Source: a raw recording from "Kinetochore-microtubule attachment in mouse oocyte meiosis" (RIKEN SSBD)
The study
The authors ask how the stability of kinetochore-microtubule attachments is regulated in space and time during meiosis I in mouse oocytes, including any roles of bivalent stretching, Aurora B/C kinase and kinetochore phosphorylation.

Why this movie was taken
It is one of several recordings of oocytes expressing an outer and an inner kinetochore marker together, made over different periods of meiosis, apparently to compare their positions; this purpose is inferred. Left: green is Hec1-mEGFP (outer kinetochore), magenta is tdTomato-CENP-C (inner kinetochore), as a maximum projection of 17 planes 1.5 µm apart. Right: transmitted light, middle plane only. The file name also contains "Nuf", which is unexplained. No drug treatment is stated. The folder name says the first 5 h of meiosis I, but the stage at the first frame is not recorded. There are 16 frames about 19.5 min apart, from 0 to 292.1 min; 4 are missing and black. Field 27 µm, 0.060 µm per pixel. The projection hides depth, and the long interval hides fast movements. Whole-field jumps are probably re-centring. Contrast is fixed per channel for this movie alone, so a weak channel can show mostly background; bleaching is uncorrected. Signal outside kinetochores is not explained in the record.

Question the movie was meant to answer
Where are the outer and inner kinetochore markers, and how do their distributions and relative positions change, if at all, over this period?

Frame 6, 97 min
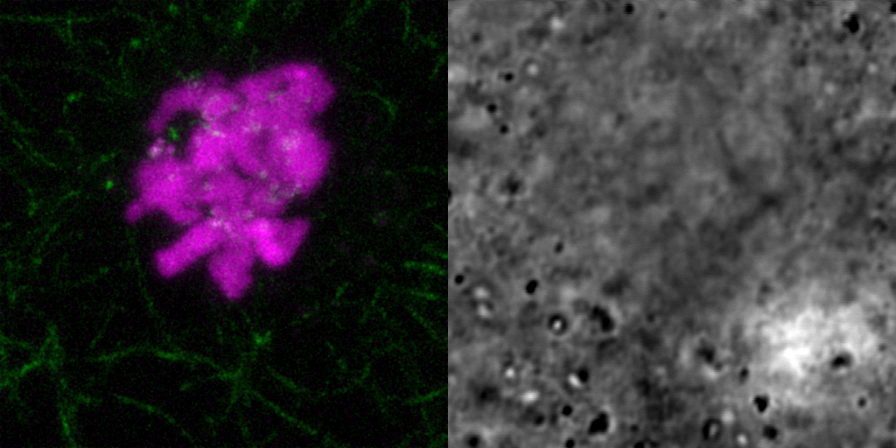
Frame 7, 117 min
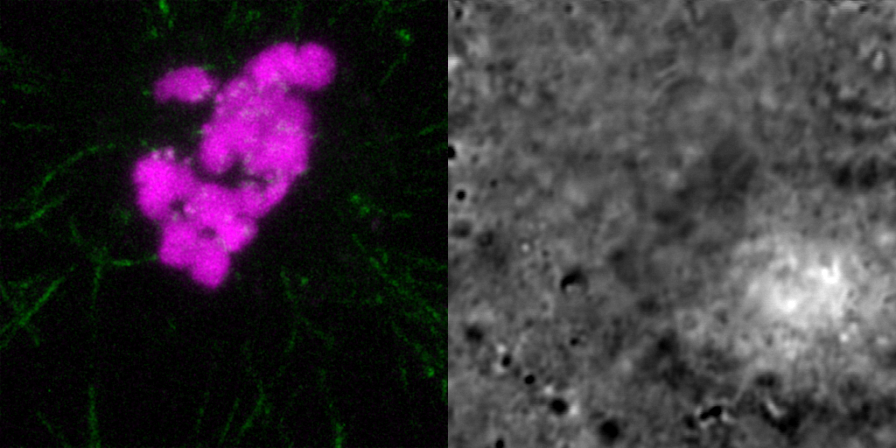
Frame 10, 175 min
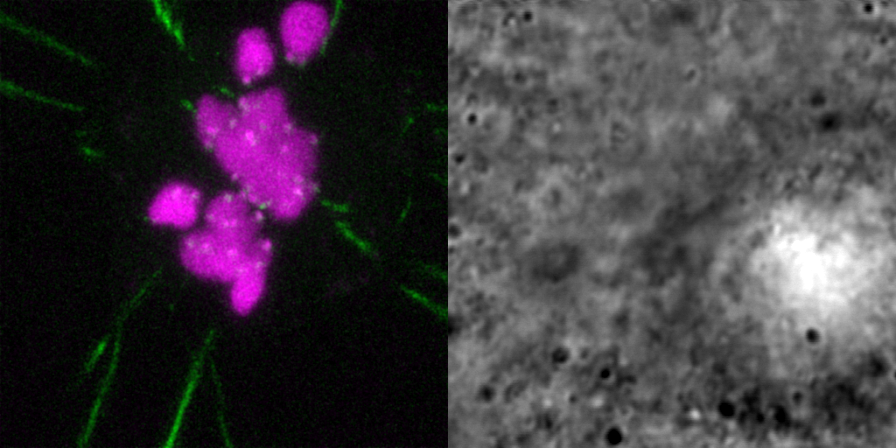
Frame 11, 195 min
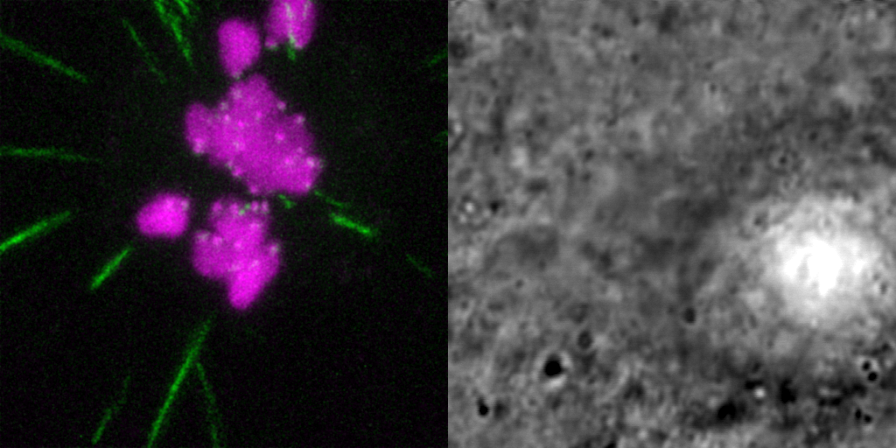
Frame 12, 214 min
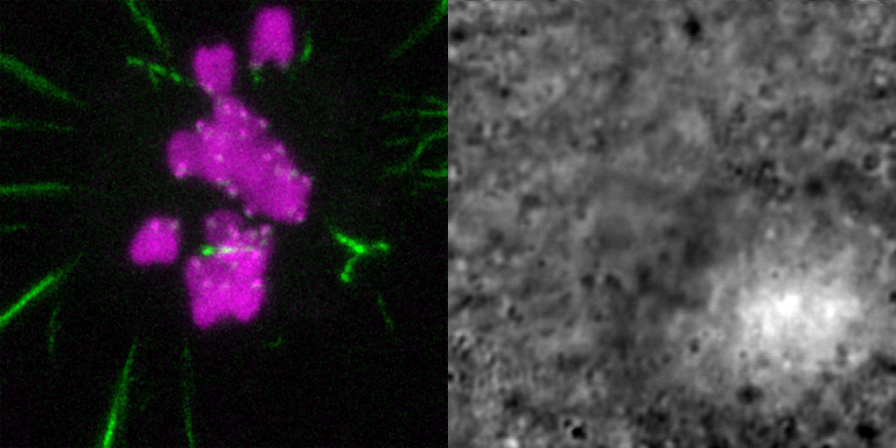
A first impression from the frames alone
Hec1 marks cytoplasmic filaments strongly but barely marks the expected spindle region. From 117 min, and most clearly at 175-273 min, bright Hec1 filaments point radially toward the bivalents but mostly stop short of them. The zone around the chromosomes holds only a faint haze. If Hec1 simply coats microtubules, the densest microtubules, those of the young spindle, should be brightest. In other systems Aurora phosphorylation of the Hec1 tail weakens microtubule binding, so a chromosome-centred kinase gradient could strip Hec1 from nearby microtubules and leave it on distant ones. This is a guess. Alternatives are that the filaments are a special stable microtubule class, that they are self-assembled Hec1/Nuf2 polymers, or that a dense organelle-free spindle excludes them physically. If the kinase reading holds, the filaments would report the reach of a phosphorylation field, which bears on the study's question.

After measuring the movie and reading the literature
Hec1 filaments lie around the oocyte spindle
In mouse egg cells made to express a glowing version of the kinetochore protein Hec1, bright Hec1 filaments are sparser near the chromosomes than a little farther out, but the fainter glow of the spindle does not dim toward the chromosomes, so these movies give no support to a chromosome-based kinase stripping Hec1 from nearby microtubules.

What this movie cannot answer comes first: tubulin was not imaged and no kinase was perturbed, so whether Hec1 favours distant microtubules over near ones is untested.

What is seen is partly what the first reader described. After nuclear envelope breakdown, Hec1-mEGFP marks kinetochores and long cytoplasmic filaments. In the main movie these are an unoriented meshwork at 97 min and point at the chromosomes from 117 min (84 segments, mean |cos| 0.893). They cover less area at 1-3 µm from chromatin than at 3-6 µm in 7 of 8 main frames, and in 25 of 30 frames across four early meiosis I movies. The 5 h movie agrees in 16 of 21 frames; meiosis II does not, 0 of 8. The gap leaks: as many as three bright segments per late frame overlie chromosomes in projection.

The spindle region is not bare. Its haze is about twice the distant cytoplasm. Maximum projection keeps the brightest plane, so it favours thin filaments over a thick haze and produces part of the contrast the reader noticed; summed haze is comparable to summed filaments even so.

A chromosome-centred stripping field predicts a dip in label toward chromatin. None was found: at matched depth inside the spindle edge, haze was slightly higher near chromatin in 46 of 61 frames from six movies, by 4-11% on average. Larger slopes measured earlier may partly be spindle thickness, and the small residue may be red bleed-through, so the claim is only that no dip is seen. A falling Hec1:tubulin ratio hidden by denser tubulin remains possible.

My own alternative, exclusion by the spindle, also met contrary evidence. At equal distance from chromatin, filaments were denser inside than outside the haze outline in 4 of 4 early movies, and sparser inside only at 5 h and in meiosis II. Projection of filaments above and below biases this, but the cause of the gap is unsettled.

The most likely account, about 55%, is that expressed Hec1 labels cytoplasmic microtubules or stable bundles, present around the intact nucleus in 4 of 4 early movies, and also the spindle diffusely. Tubulin-free Hec1/Nuf2 polymers are the main rival. Filaments decline in 3 of 4 early movies, not in the main one; haze clearly rises in only one, so label transfer is not shown.

The source paper was not available. The nearest opened paper places Hec1 outside the oocyte nucleus before breakdown (PMC3659288); only the filaments and their gap are additional. This is probably a feature of expressed Hec1 and not a usable readout of kinase reach.

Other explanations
1. Chromosome-centred Aurora field strips Hec1 from nearby microtubules (first reader), about 7%. For: gap in 25 of 30 early frames; tail phosphorylation lowers microtubule affinity (PMC7054225). Against: no haze dip (46 of 61 frames the other way); bright bars overlie chromatin in 4 of 4 late main frames in projection (214-292 min). Not excluded: a lower Hec1:tubulin ratio near chromatin, hidden by denser tubulin there.
2. Tubulin-free Hec1/Nuf2 polymers, about 25%. For: short straight thick bars at 5 h and in MII, present for many 1-min frames. Against: early filaments form a fine curved network around the nucleus like interphase microtubules.
3. Exclusion by the spindle as the cause of the gap: untested in 3D, and its projection test came out against it in early MI. At equal chromatin distance (1-4 µm), filament area inside versus outside the haze outline was main 3.75 v 1.27%, L6 5.86 v 3.63, L12 3.12 v 2.50, L19 3.31 v 1.03 (against, 4 of 4); 5 h 0.32 v 0.60, MII 0.06 v 0.30 (for, 2 of 2). Filaments above or below the spindle, and outlines widened by filaments, bias the early test. For: transmitted-light texture is lower in the haze zone (6.2-8.6 v 11.4-12.6, 7 of 7 main frames, middle plane), expected of an organelle-poor region.
4. Other causes, such as a separate microtubule class or microtubule loss near chromatin, about 13%.
5. Noise or saturation: rejected for filaments. Projection and fixed contrast do produce part of the "strong versus faint" impression.

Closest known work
Nearest: PMC3659288 (opened in part): in GV mouse oocytes most Hec1 is outside the nucleus, then punctate at kinetochores after GVBD. Same cells and protein; passages read do not describe filaments or a gap.
PMC7054225 (opened in part): review; Aurora phosphorylation lowers Hec1 microtubule affinity; NDC80 clusters on microtubules in vitro. Gives the proposed mechanism, not the oocyte pattern.
PMC12214816 (opened in part): tagged NDC80-WT/9A/9D and NUF2-HA in mouse oocytes; no cytoplasmic filaments in passages read.
PMC7253481 (opened in part): Ndc80ΔN alone does not reach kinetochores, coexpressed Ndc80ΔN/Nuf2ΔN rescues bipolarization; no filaments in passages read.
PMC10899211 (opened in part): a spindle domain enriched in regulators including AURKA; Hec1 not mentioned in passages read.
PMC3030568 (opened in part): EGFP-Hec1 in HeLa alters attachments; different cell and N-terminal tag.
Left as new: only the description of expressed-Hec1 cytoplasmic filaments and their gap in these movies.

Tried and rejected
"Haze rises toward chromatin" was narrowed to "does not dip" after matching depth inside the spindle edge. "Filaments follow the spindle outline" was withdrawn for early MI: 4 of 4 early movies went the other way in projection. Transfer of label from filaments to spindle was not supported. First profile counted kinetochore rows as filaments and was redone; late L6, L19 and MII "inside" counts remain kinetochore-contaminated. In main, 26 of 84 filament calls fell inside the first haze outline, 14 of them within 1 µm of chromatin; that outline included filament blobs. Drift of the bars was seen by eye, not tracked.

